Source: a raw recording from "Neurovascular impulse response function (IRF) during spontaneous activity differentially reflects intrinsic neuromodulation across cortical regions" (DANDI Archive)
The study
The authors use widefield imaging of dorsal cortex in awake, head-fixed mice to follow spontaneous neuronal calcium, release of a neuromodulator (norepinephrine or acetylcholine) and haemoglobin, while pupil, whisking and body movement track arousal.

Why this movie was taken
It is one of many resting-state recordings collected to relate neuronal activity to blood signals across brain states; this excerpt was not chosen for any event. Female Thy1-jRGECO1a mouse, windows over both hemispheres, anterior up (the picture may be rotated or mirrored), no stimulus or drug stated. Three panels show the same field: left, neuronal calcium (jRGECO1a, -5.4 to +7.0% dF/F); middle, acetylcholine (GRAB-ACh, -3.0 to +4.3% dF/F); right, total haemoglobin, i.e. blood volume (-2.5 to +2.1 uM). Brighter is more, relative to each pixel's clip median, so steady differences between areas are removed. Black is outside the exposed cortex. 181 frames cover 54 s (0.3 s per frame); in the middle and right panels every other frame is interpolated. Fluorescence was corrected for haemoglobin absorption, but vessel artefacts can remain; motion and bleaching were not corrected. Smoothed; single cells are not resolved; spatial scale not recorded. Pupil was 19-26% of eye diameter (recording median 25).

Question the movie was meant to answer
How do spontaneous calcium, acetylcholine and blood volume vary over the cortex, and does the coupling between neuronal activity and blood signals depend on neuromodulation?

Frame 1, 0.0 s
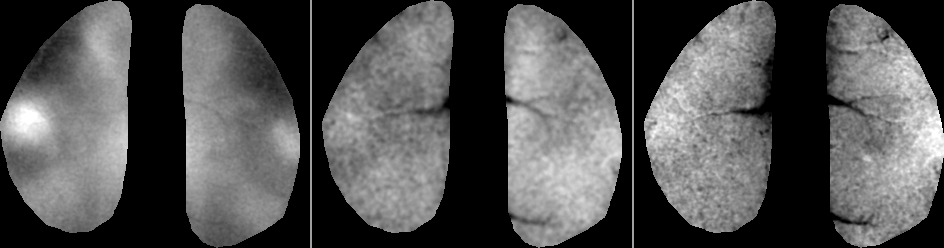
The dorsal cortex of an awake mouse is running on its own spontaneous activity, with no stimulus. Thy1-driven jRGECO1a reports calcium in mainly excitatory pyramidal neurons, pooled over local populations and their processes. GRAB-ACh reports extracellular acetylcholine, released in cortex largely by basal forebrain axons whose firing rises with arousal. Haemoglobin reports blood volume: in other work, active neurons and their neighbours dilate arterioles, so volume rises about a second or more after calcium. Neuromodulators can also act on vessels, and the experiment asks whether they change that coupling.

At this moment activity is regional. Pyramidal neurons in a lateral patch, probably somatosensory (perhaps whisker) cortex, are strongly active in one hemisphere, with a weaker counterpart in the other, as expected of areas linked through the callosum. Anterolateral cortex is below its median calcium on both sides. Acetylcholine shows no matching hotspot, only a modest posterior elevation clearest in one hemisphere. Blood volume is highest laterally on the side with the weaker calcium patch, so it may reflect earlier activity, while the stronger patch has little response yet. Large vessels near the midline hold less blood than their median; their dark imprint in GRAB-ACh is probably residual absorption or motion artefact. The small pupil range suggests fairly quiet wakefulness.

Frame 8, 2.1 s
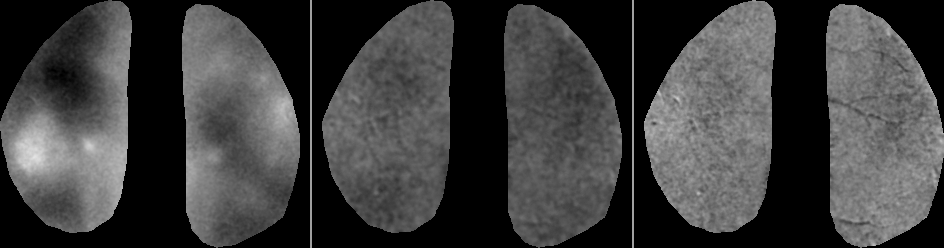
Pyramidal populations are firing in brief, regional bursts that shift place within a few hundred milliseconds. The first lateral patch collapsed by 0.3 s. At 1.2 s far-lateral cortex in the other hemisphere dropped far below its median, with only a shallow dip opposite. Calcium then surged at the far-lateral edge of both hemispheres, probably in whisker-related or neighbouring somatosensory cortex, peaked near 1.8 s and fell steeply one frame later. The paired surge fits callosal coupling or shared thalamic drive; in other work, silencing callosal terminals weakens correlation between the two barrel cortices, mainly in quiet wakefulness (PMC8253780). Now a more posterior patch and a small medial focus are active on the side of the first patch, while anterior cortex there is below its median.

Acetylcholine instead falls over about a second on both sides, earlier in the hemisphere that began higher, as expected if diffuse basal forebrain input is easing, perhaps with falling arousal. Some of this could be residual haemoglobin absorption or bleaching, since blood volume also falls after a broad high at about 0.6–1.2 s, and both are below their medians by 1.8 s; so far the two have not separated.

No focal blood-volume rise clearly followed the first patch; any response to the later surge may still be pending. The midline vessels' rapid fading and contrast reversal favour motion.

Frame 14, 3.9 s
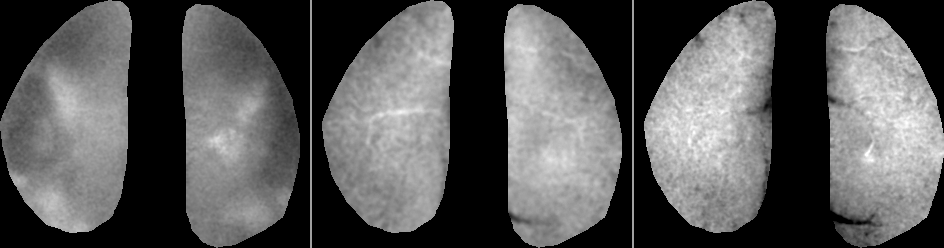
Pyramidal populations pass through a chain of paired bursts, each replaced within about 0.3 s. Calcium builds in mid-posterior cortex on both sides and peaks at 2.7 s, most strongly in a central, probably parietal or somatosensory, patch of the previously weaker hemisphere. By 3.0 s medial parts of that patch and its mirror counterpart are below median, probably through recruited inhibition or withdrawn drive, while anterolateral cortex fires on both sides. Far-lateral cortex fires bilaterally at 3.3 s as anterolateral cortex falls below median, and at 3.6–3.9 s activity returns to medial and mid-cortical territory. This mirrored order again favours callosal or shared thalamic input.

Blood volume starts rising near 3.0 s and is raised over mid and lateral cortex by 3.6 s, plausibly a delayed, pooled response to earlier surges. Midline cortex and the large vessels darken sharply at the same sample, as they were at the start, so movement may contribute. A small vessel branch within the burst site brightens by 3.6 s, possibly local dilation, though motion could mimic it.

Acetylcholine rises almost everywhere between 3.0 and 3.6 s, suggesting renewed basal forebrain release. Its recovery argues against bleaching as the cause of the earlier fall. However, it rises with blood volume and carries vessel imprints, so residual haemoglobin contamination remains possible.

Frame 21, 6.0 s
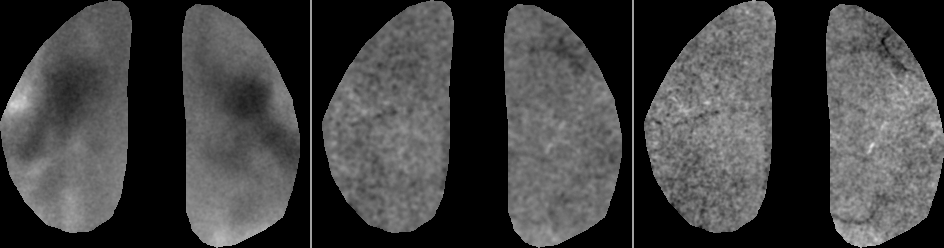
Pyramidal populations swing from a burst into quiet, this time deeply and on both sides. A mid-lateral, probably somatosensory, patch fires first in one hemisphere at 4.2 s. By 4.5 s it has weakened, while the other hemisphere, the one that burst at 2.7 s, fires strongly in mid-cortex. That burst eases by 4.8 s, but calcium stays moderately raised over much of cortex until 5.4 s, then drops within about 0.3 s. At 6.0 s mid-cortex is far below median on both sides, although one far-lateral edge remains active. Shared quiet suggests recruited inhibition or a common loss of thalamic or callosal drive, perhaps a synchronised "down" state.

Acetylcholine peaks near 4.2 s, is still well raised at 5.4 s, then returns to its median by 6.0 s, as expected if basal forebrain input eases. In other work basal forebrain activation desynchronises cortex (PMC3540901), so less acetylcholine could favour synchronised quiet, but it cannot be shown to cause this one. Blood volume also peaks near 4.2 s but is below median by 5.4 s while acetylcholine remains high, so haemoglobin alone does not explain the acetylcholine signal.

The vessel branch near the burst turns dark by 5.4 s and bright again at 6.0 s, reversals too quick to match a dilation, so motion or focus is the likelier cause.

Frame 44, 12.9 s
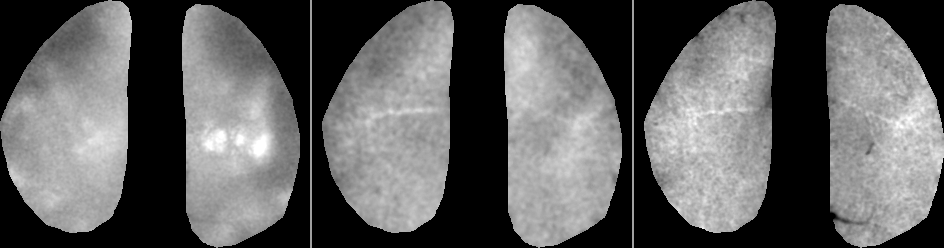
Pyramidal populations alternate between mirrored regional patterns before a broad rise with a focal burst. The quiet does not persist: far-lateral cortex fires on both sides at 6.3 s, then anterolateral and far-lateral cortex falls deeply below median by 6.9 s, most in one hemisphere, as paired mid-cortical patches fire. At 7.2 s far-lateral, probably somatosensory, cortex is quiet on both sides, and by 7.8 s adjacent anterolateral cortex is active on both, so this is regional rather than a global down state. Calcium is broadly raised in medial and posterior cortex at 8.1 s, and one hemisphere sinks into a wide trough by 9.9 s. By 12.9 s calcium is raised across much of cortex but not anteriorly, with bright mid-posterior foci in one hemisphere and a faint medial counterpart in the other. A vessel branch crosses one gap between the foci, so they may partly be one population divided by its shadow.

Acetylcholine rises broadly by 8.4 s, just after the broad calcium rise, falls to a low at 12.0 s, then begins to recover with calcium, possibly a brief arousal shift. Blood volume is high at 8.4–9.0 s, about a second or less after the calcium rise, plausibly a pooled response. At 12.0 s blood volume is near its median, so haemoglobin alone cannot explain the acetylcholine low, although shared vessel imprints persist.

The vessel branch, previously bright, is dark during this burst, which again favours motion over local dilation.

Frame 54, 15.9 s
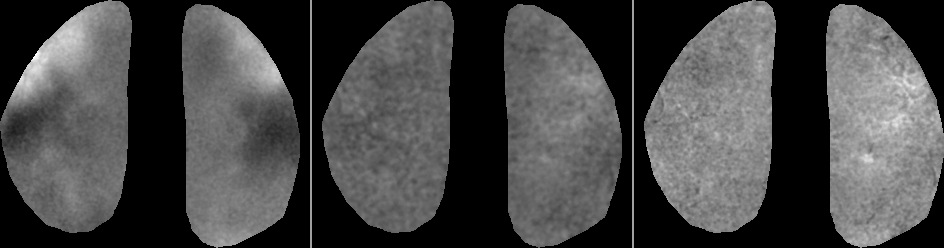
Pyramidal populations produce the broadest and strongest rise so far, then return to a mirrored regional pattern. The 12.9 s foci grow and merge at 13.2 s, ease by 13.5 s, and the same mid-posterior cortex fires most strongly at 14.1–14.4 s while calcium is raised over nearly all of both hemispheres. Branching vessel shadows cross the burst, which supports a single divided population. By 15.9 s anterolateral cortex is active on both sides while adjacent far-lateral, probably somatosensory, cortex is below median. This resembles 7.5–7.8 s, suggesting a recurring network state.

Acetylcholine jumps to its highest level so far at 13.2 s, about 3% or more above median and together with the first burst, then falls broadly to near its median by 15.9 s. This fits a strong cholinergic release with brief arousal, although the midline vessels darken at the same sample and movement may contribute. Blood volume peaks at 13.8 s, drops abruptly by 14.4 s and then partly recovers while acetylcholine keeps falling, so haemoglobin alone cannot explain the decline. The sudden darkening of large vessels on both sides favours motion, although real emptying is possible.

The vessel branch at the burst site flips from dark to bright between 13.2 and 13.8 s and then fades, as motion would make it do. A small diffuse patch beside it, however, stays bright from 14.4 s onward, which is better evidence for a local rise in blood volume after the burst.

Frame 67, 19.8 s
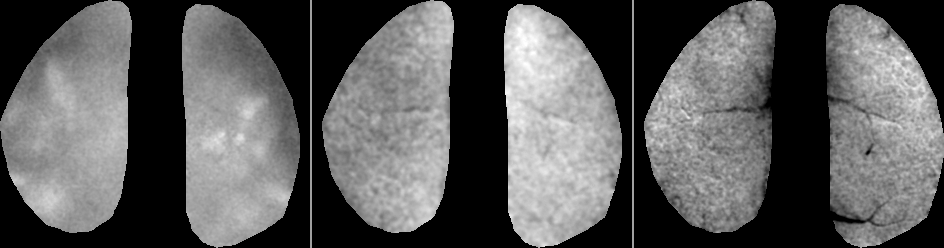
Pyramidal populations repeat a sequence of regional states. Lateral cortex in one hemisphere falls far below median at 16.2 and again at 16.8 s, between brief firing. By 17.1 s an arc-shaped mid-cortical burst occupies the other hemisphere, with a posterolateral patch opposite. Far-lateral cortex fires on both sides at 17.4 s, but by 18.0–18.3 s the hemispheres diverge: it fires again on the burst side at 18.0 s, while lateral and posterolateral cortex opposite becomes deeply quiet at 18.3 s, so callosal or shared drive does not always dominate. The mirrored anterolateral state returns at 19.2 s, far-lateral cortex fires on one side at 19.5 s, and by 19.8 s calcium is raised across medial cortex with clustered mid-cortical foci and a quieter anterior cortex.

Acetylcholine stays near or below median until 19.2 s apart from a small rise at 17.4 s, then jumps almost everywhere by 19.8 s. It is larger on the burst side, but earlier rises favoured the same hemisphere, so this asymmetry need not reflect the burst. This could be rapid basal forebrain release with a brief arousal shift. Blood volume falls near the midline and large vessels darken simultaneously, so motion or residual absorption may contribute. They also darkened at 16.8 s with acetylcholine low, so vessel darkening alone does not create an acetylcholine rise.

Blood volume rises broadly at 17.4 s. The vessel branch at the arc's posterior end is dark 1.5 s after that burst, against local dilation.

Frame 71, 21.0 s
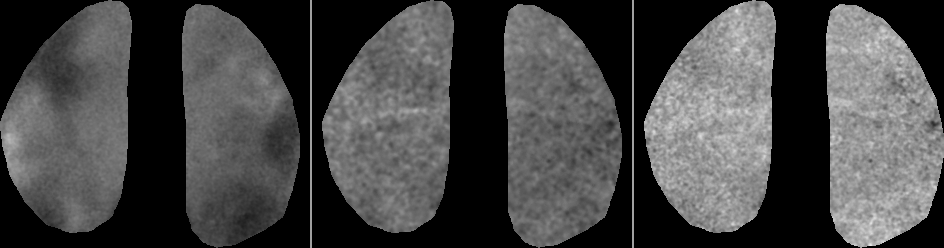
Pyramidal populations alternate between firing and silence within a few hundred milliseconds. Calcium flares posterolaterally in one hemisphere at 20.1 s. The other hemisphere's posterior, possibly visual, cortex fires at 20.4 s, then is well below median by 21.0 s. There, the mid-cortical foci fade, fall silent at 20.4 s, refire at 20.7 s and fade again, a cycle of roughly 0.9 s. This could be slow, synchronised alternation of excitation with inhibition or withdrawn drive. By 21.0 s anterolateral cortex on one side and far-lateral cortex on the other are silent, so the silences are not mirrored.

Acetylcholine falls on both sides, most steeply where it had jumped, possibly as release stops and the transmitter is hydrolysed. Blood volume meanwhile recovers broadly. The large vessels' dark imprints vanish by 20.4 s, and some turn bright in both signals. The 19.8 s acetylcholine jump thus lasted barely one measured sample and coincided with vessel darkening, making motion a stronger alternative to the arousal shift suggested earlier.

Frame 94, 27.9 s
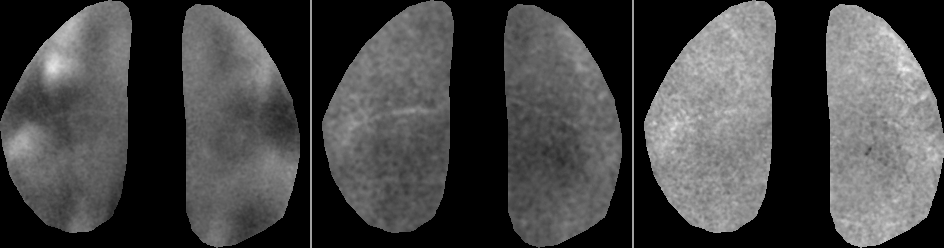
Pyramidal populations become sharply regional, yet still fire in strong mirrored bursts, as acetylcholine sinks to its deepest low so far. From 21.3 to 22.2 s lateral-to-anterolateral cortex in one hemisphere is repeatedly far below median, while far-lateral cortex opposite fires at 21.6 s. At 22.8 s far-lateral cortex fires intensely on both sides, followed 0.3 s later by paired anterolateral bursts. Low acetylcholine therefore does not prevent large paired activity, although it could favour this alternation. At 24.0 s calcium is broadly raised in mid and medial cortex as acetylcholine jumps and the midline vessels darken, the combination seen at 19.8 s. One anterolateral site fires at 25.5 s, both fire very strongly at 26.1 s, far-lateral cortex follows at 26.4 s and mid-cortex at 26.7 s. By 27.9 s the state with active anterolateral and quiet far-lateral cortex recurs, stronger on one side.

The low at 22.2–23.4 s outlasts one sample, favouring a real pause in basal forebrain release, although blood volume also dips. Later, acetylcholine falls mainly in posterior cortex while blood volume stays raised laterally, so the two separate spatially.

Blood volume rises over both anterolateral sites at 24.0 s, 0.9 s after their 23.1 s burst. It rises again, more strongly, at 27.0 s, 0.9 s after the paired 26.1 s burst, reaching about 2 uM there against 0.9 uM on average. This repeated match of place and delay is the clearest evidence yet for local neurovascular coupling, on top of a broader rise.

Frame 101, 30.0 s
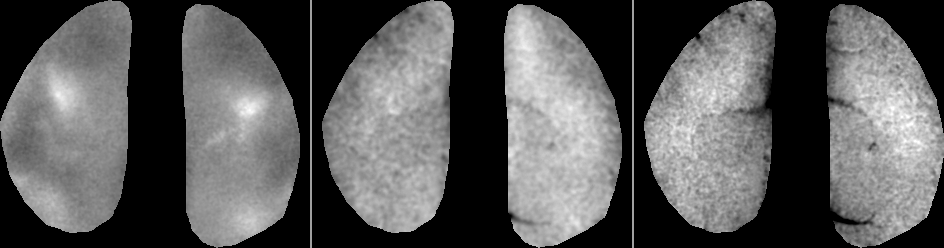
Pyramidal populations leave the active-anterolateral, quiet-far-lateral state by reversing it. Far-lateral, probably somatosensory, cortex on the quieter side fires by 28.2 s. Posterior, probably visual, cortex then falls far below median on both sides at 28.5 s, followed at 28.8 s by anterolateral cortex, more deeply on the far-lateral burst side and by 29.1 s on both. That hemisphere produces one of the clip's largest lateral bursts at 29.4 s, with a weaker far-lateral counterpart opposite, perhaps as rebound excitation. By 29.7 s activity is broad, raised across medial, mid and posterior cortex of both hemispheres with clustered mid-cortical foci. At 30.0 s calcium is more even, with mirrored foci in mid-anterior cortex, probably limb sensorimotor, suggesting shared drive.

Acetylcholine bottoms near 28.8 s, begins recovering with the burst and is high almost everywhere by 30.0 s, just after the broad calcium rise. Renewed basal forebrain release with a brief arousal shift fits. However, large vessels darken abruptly again, as at 19.8 and 24.0 s, so movement could accompany or mimic this rise. Blood volume meanwhile increases over the burst site to about 1 uM above the cortical mean, 0.6 s after the burst, but the mirror site rises almost as much and had begun by 29.4 s. That favours a shared vascular influence, or responses to activity on both sides, over a purely one-sided response.

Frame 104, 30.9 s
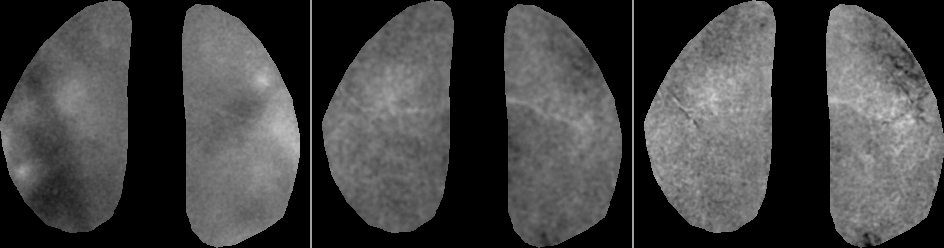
Pyramidal populations leave the brief mirrored state and their hemispheres fall out of step. The paired mid-anterior foci fade from 30.3 s. In one hemisphere far-lateral, probably somatosensory, cortex fires at 30.3–30.6 s while posterior, probably visual, cortex falls deeply silent. By 30.9 s the silence has extended forward into mid-lateral cortex, leaving a small posterolateral focus. Opposite, the former focus drops below median by 30.6 s, and far-lateral cortex is strongly active by 30.9 s, as the first side's surge collapses. This order could reflect callosal recruitment, but separate thalamic drive is equally possible.

Acetylcholine falls steeply on both sides, although posterior blood volume changes little, so haemoglobin alone is a poor explanation; release may have stopped. However, transverse vessels flip from dark to bright in both signals by 30.6 s, as after 19.8 s. This weakens the arousal shift proposed at 30.0 s and strengthens motion. Blood volume becomes more even, with its lateral rise receding and no clear local response to the new bursts yet.

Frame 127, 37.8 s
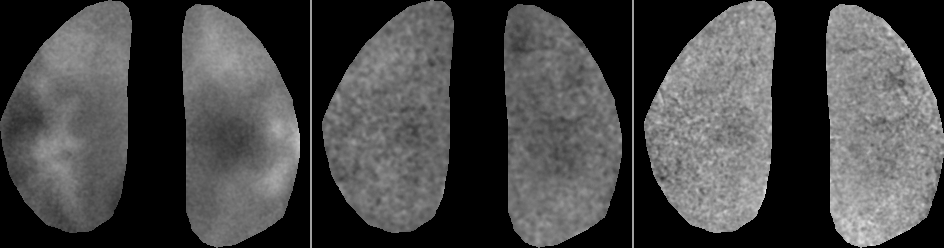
Pyramidal populations move between broad activity and sharply regional states. Far-lateral cortex fires strongly on both sides at 31.5 s, activity spreads to mid-lateral cortex at 31.8 s, and calcium is raised across mid-cortex on both sides at 32.1 s. It then fragments into a wide trough at 33.6–34.8 s, deepest anterolaterally and laterally in one hemisphere. Broad mid-posterior activity with small foci returns by 35.4 s. Far-lateral, probably somatosensory, cortex fires mainly on one side at 36.0 s and again, with a weaker partner, at 36.6 s. By 37.8 s the stronger far-lateral site is below median beside a branching active patch, while mid-cortex opposite is quiet and its lateral rim active, so the mirroring has broken.

Blood volume swings from a low at 31.2–31.8 s to its highest level so far at 33.0 s. Its spatial pattern there matches the calcium pattern of 31.8 s, 1.2 s earlier, a strong case for a delayed response. Acetylcholine peaks in the same sample with much the same pattern, so residual absorption is likely in that peak.

Blood volume drops by 35.4 s, most at the midline, as acetylcholine rises most medially and broad calcium activity returns. A brief arousal shift with real release is possible, but so is movement or residual absorption. Vessels show paired bright and dark edges around 31.8–32.4 s, indicating sideways motion, but darken without bright partners at 35.4 s, so sideways motion alone is a poorer explanation there. By 37.8 s both signals are nearly even while calcium stays strongly regional.

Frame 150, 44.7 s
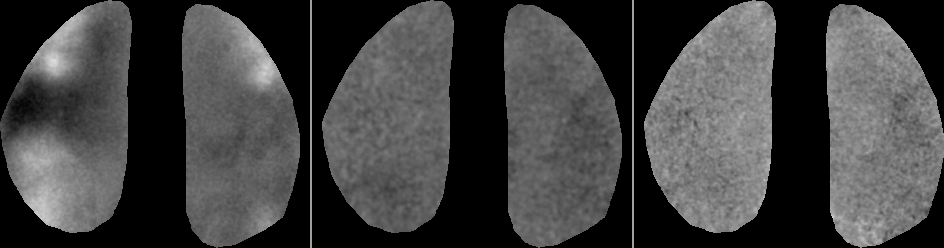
Pyramidal populations move through paired bursts and two broad rises into deep regional troughs. Far-lateral cortex fires at 38.1–38.4 s, paired anterolateral bursts follow at 38.7 s with posterior cortex active, and at 39.0 s calcium is raised across much of medial cortex, with clustered mid-cortical foci in one hemisphere. A second broad rise at 39.6 s drives those foci harder and includes far-lateral cortex on both sides. Acetylcholine is high almost everywhere at 39.0 s, fitting a brief arousal-linked release, but large midline vessels darken again, so movement or residual absorption may contribute. By 41.4 s acetylcholine is deeply low on both sides, and an oblique quiet band, far deeper in one hemisphere, borders an active far-lateral rim.

Calcium evens out by 42.3 s while acetylcholine is still low laterally, then much of lateral and posterior cortex on both sides falls below median at 43.2 s. The active-anterolateral, quiet-far-lateral state recurs at 43.5 s, and by 44.7 s one hemisphere's quiet reaches medially between active anterolateral and posterolateral cortex. Paired anterolateral foci suggest shared drive. Acetylcholine is now nearly even, so deep quiet does not require its low.

Blood volume falls to its lowest of the clip at 40.8–41.4 s on both sides. That fall begins before the deep band appears, so it is not a response to the band's lost activity. Acetylcholine falls with it, so shared absorption may deepen the acetylcholine low.

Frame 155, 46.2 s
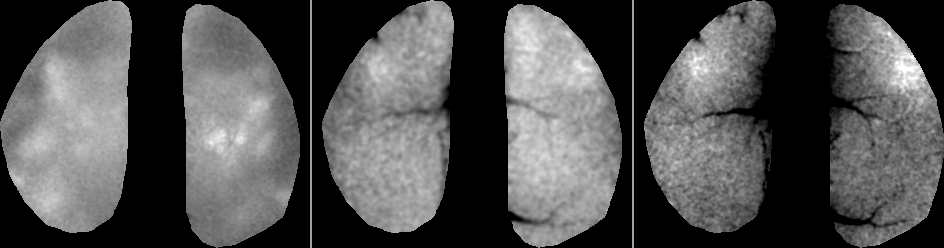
Pyramidal populations hold the active-anterolateral, silent-far-lateral state, then abruptly replace it with broad activity. The paired anterolateral foci, probably sensorimotor, pulse together and are strong at 45.3 and 45.9 s, supporting shared drive. Far-lateral cortex joins on both sides at 45.0–45.3 s but is silent again by 45.6 s, most deeply in one hemisphere. By 46.2 s calcium is raised across mid-cortex, with clustered foci in one hemisphere and quieter anterior cortex, repeating the 19.2–19.8 s transition.

Acetylcholine rises almost everywhere between 45.6 and 46.2 s as large vessels and midline blood volume darken, as at 19.8 s. The recurrence suggests a linked brain-state event: perhaps brief arousal with cholinergic release and movement, or real vessel emptying.

Blood volume rises locally over both anterolateral foci from about 45.6 s, a second or more after they became active. This is the best candidate yet for local neurovascular coupling. Matching acetylcholine patches could be focal release or imperfect haemoglobin correction.

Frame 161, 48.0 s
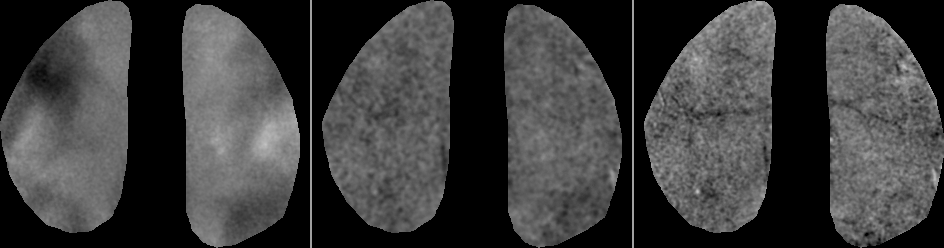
Pyramidal populations pass from broad activity through one-sided bursts into a brief mirrored state, which breaks within 0.3 s. The clustered mid-cortical activity flares at 46.5 s, then far-lateral, probably somatosensory, cortex opposite fires at 46.8 s. By 47.7 s anterolateral and lateral patches fire together on both sides while posterior, probably visual, cortex is quiet, suggesting shared drive. By 48.0 s one anterolateral site has fallen well below median, perhaps through recruited inhibition, and far-lateral cortex opposite is active.

Blood volume stays high over both anterolateral foci through 46.8 s, even as the large vessels' darkening vanishes, then fades after calcium there has quietened. This strengthens the case for local neurovascular coupling; any response to the 47.7 s burst is still pending.

Acetylcholine holds its raised level until 46.8 s, then falls almost uniformly to a low by 48.0 s, probably as basal forebrain release eases. Blood volume meanwhile swings from below to above its median and back, so haemoglobin alone explains the broad acetylcholine signal poorly. Its anterolateral patches fade alongside those in blood volume, favouring residual absorption over focal release.

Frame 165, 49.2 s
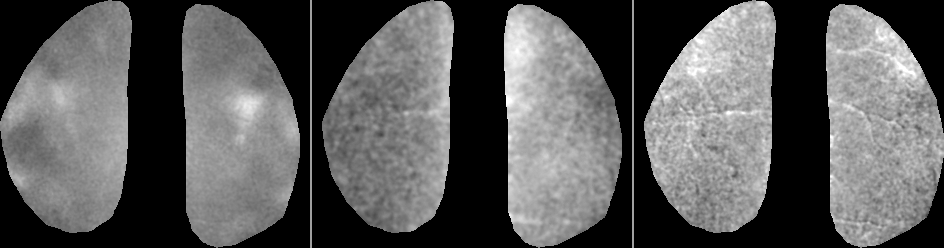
Pyramidal populations fall into the broadest silence of this stretch, then recover within about 0.3 s. At 48.3 s medial and posterior cortex is deeply quiet on both sides while one far-lateral site and paired anterior foci fire, suggesting a shared loss of drive with sensorimotor cortex spared. By 48.6 s both anterolateral sites are strongly active as that far-lateral cortex falls silent. Activity then shifts posteriorly and is broadly raised across medial cortex at 48.9 s, becoming more even by 49.2 s, with one strong mid-cortical focus and a faint counterpart.

Blood volume rises over both anterolateral sites by 48.6 s, about 0.9 s after the 47.7 s burst, probably the pending local response, although renewed firing there could contribute.

Acetylcholine is low at 48.6 s, then rises by 49.2 s, just after the broad calcium rise and much more in one hemisphere, without matching blood-volume asymmetry. The same hemisphere led nearly every earlier rise, so uneven sensor expression or optics is likelier than release confined to this event. Vessels flip from dark to bright, so motion remains plausible. Here vessel darkening accompanies low acetylcholine, as at 16.8 s, weakening the linked event proposed at 46.2 s.

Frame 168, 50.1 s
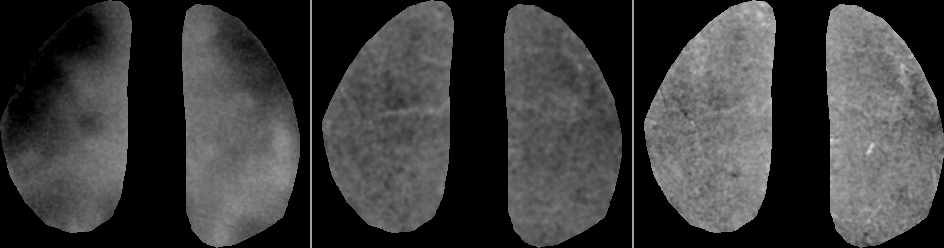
Anterolateral and lateral pyramidal populations shut down together, about 1.5 s after the paired anterolateral burst at 48.6 s. The strong mid-cortical focus fades by 49.5 s and briefly refires at 49.8 s, with far-lateral cortex on its side. Quiet builds over successive samples in the opposite hemisphere, becoming profound by 50.1 s, when anterolateral cortex on the focus side also falls far below median. Medial and posterior cortex is largely spared, the reverse of 48.3 s. This suggests a regional loss of thalamic or callosal drive, perhaps with recruited inhibition.

Acetylcholine falls from its peak to about its median on both sides by 49.8 s and appears to be falling still, probably as release eases. The deepest quiet therefore comes while acetylcholine is near its median, so an acetylcholine low is not needed for it. Its hemispheric asymmetry disappears within 0.6 s, making sustained one-sided release unlikely.

Blood volume over both anterolateral sites fades after 49.2 s, probably the end of the earlier burst's response; any effect of the new quiet is probably still pending. A short vessel segment near the mid-cortical focus brightens by 49.8 s, as the same branch has done before without consistent bursts, so motion is at least as likely as local dilation.

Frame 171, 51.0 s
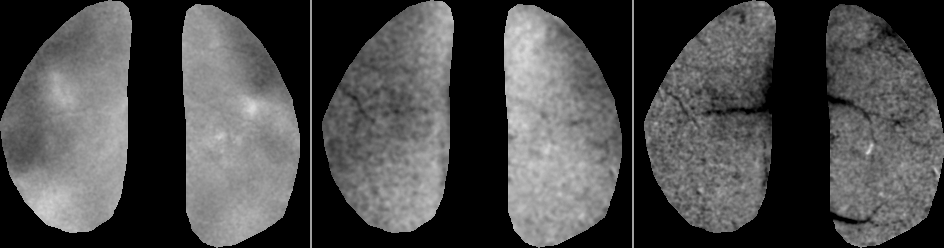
Pyramidal populations rebound from the lateral silence into one of the clip's strongest paired bursts, then settle into more even activity. By 50.4 s the silence has largely lifted and posterolateral patches are active on both sides. At 50.7 s far-lateral, probably somatosensory, cortex fires intensely in both hemispheres with weaker paired anterior foci, while mid-cortex between them falls silent. This mirroring favours shared thalamic or callosal drive, with inhibition probably recruited medially. By 51.0 s the burst is gone, calcium is raised across medial and posterior cortex, and small foci fire within the formerly quiet territory.

Acetylcholine rises between the measured samples at 50.4 and 51.0 s, from a low and again more in the same hemisphere, as large vessels and midline blood volume darken on both sides. This revives the linked event proposed at 46.2 s, though motion or residual absorption may contribute. Blood volume falls almost everywhere rather than only over the silenced lateral cortex, and any response to the burst is pending. The short vessel segment stays bright through both the lateral silence and the burst, so its brightness does not follow local firing and motion or focus remains the likelier cause.

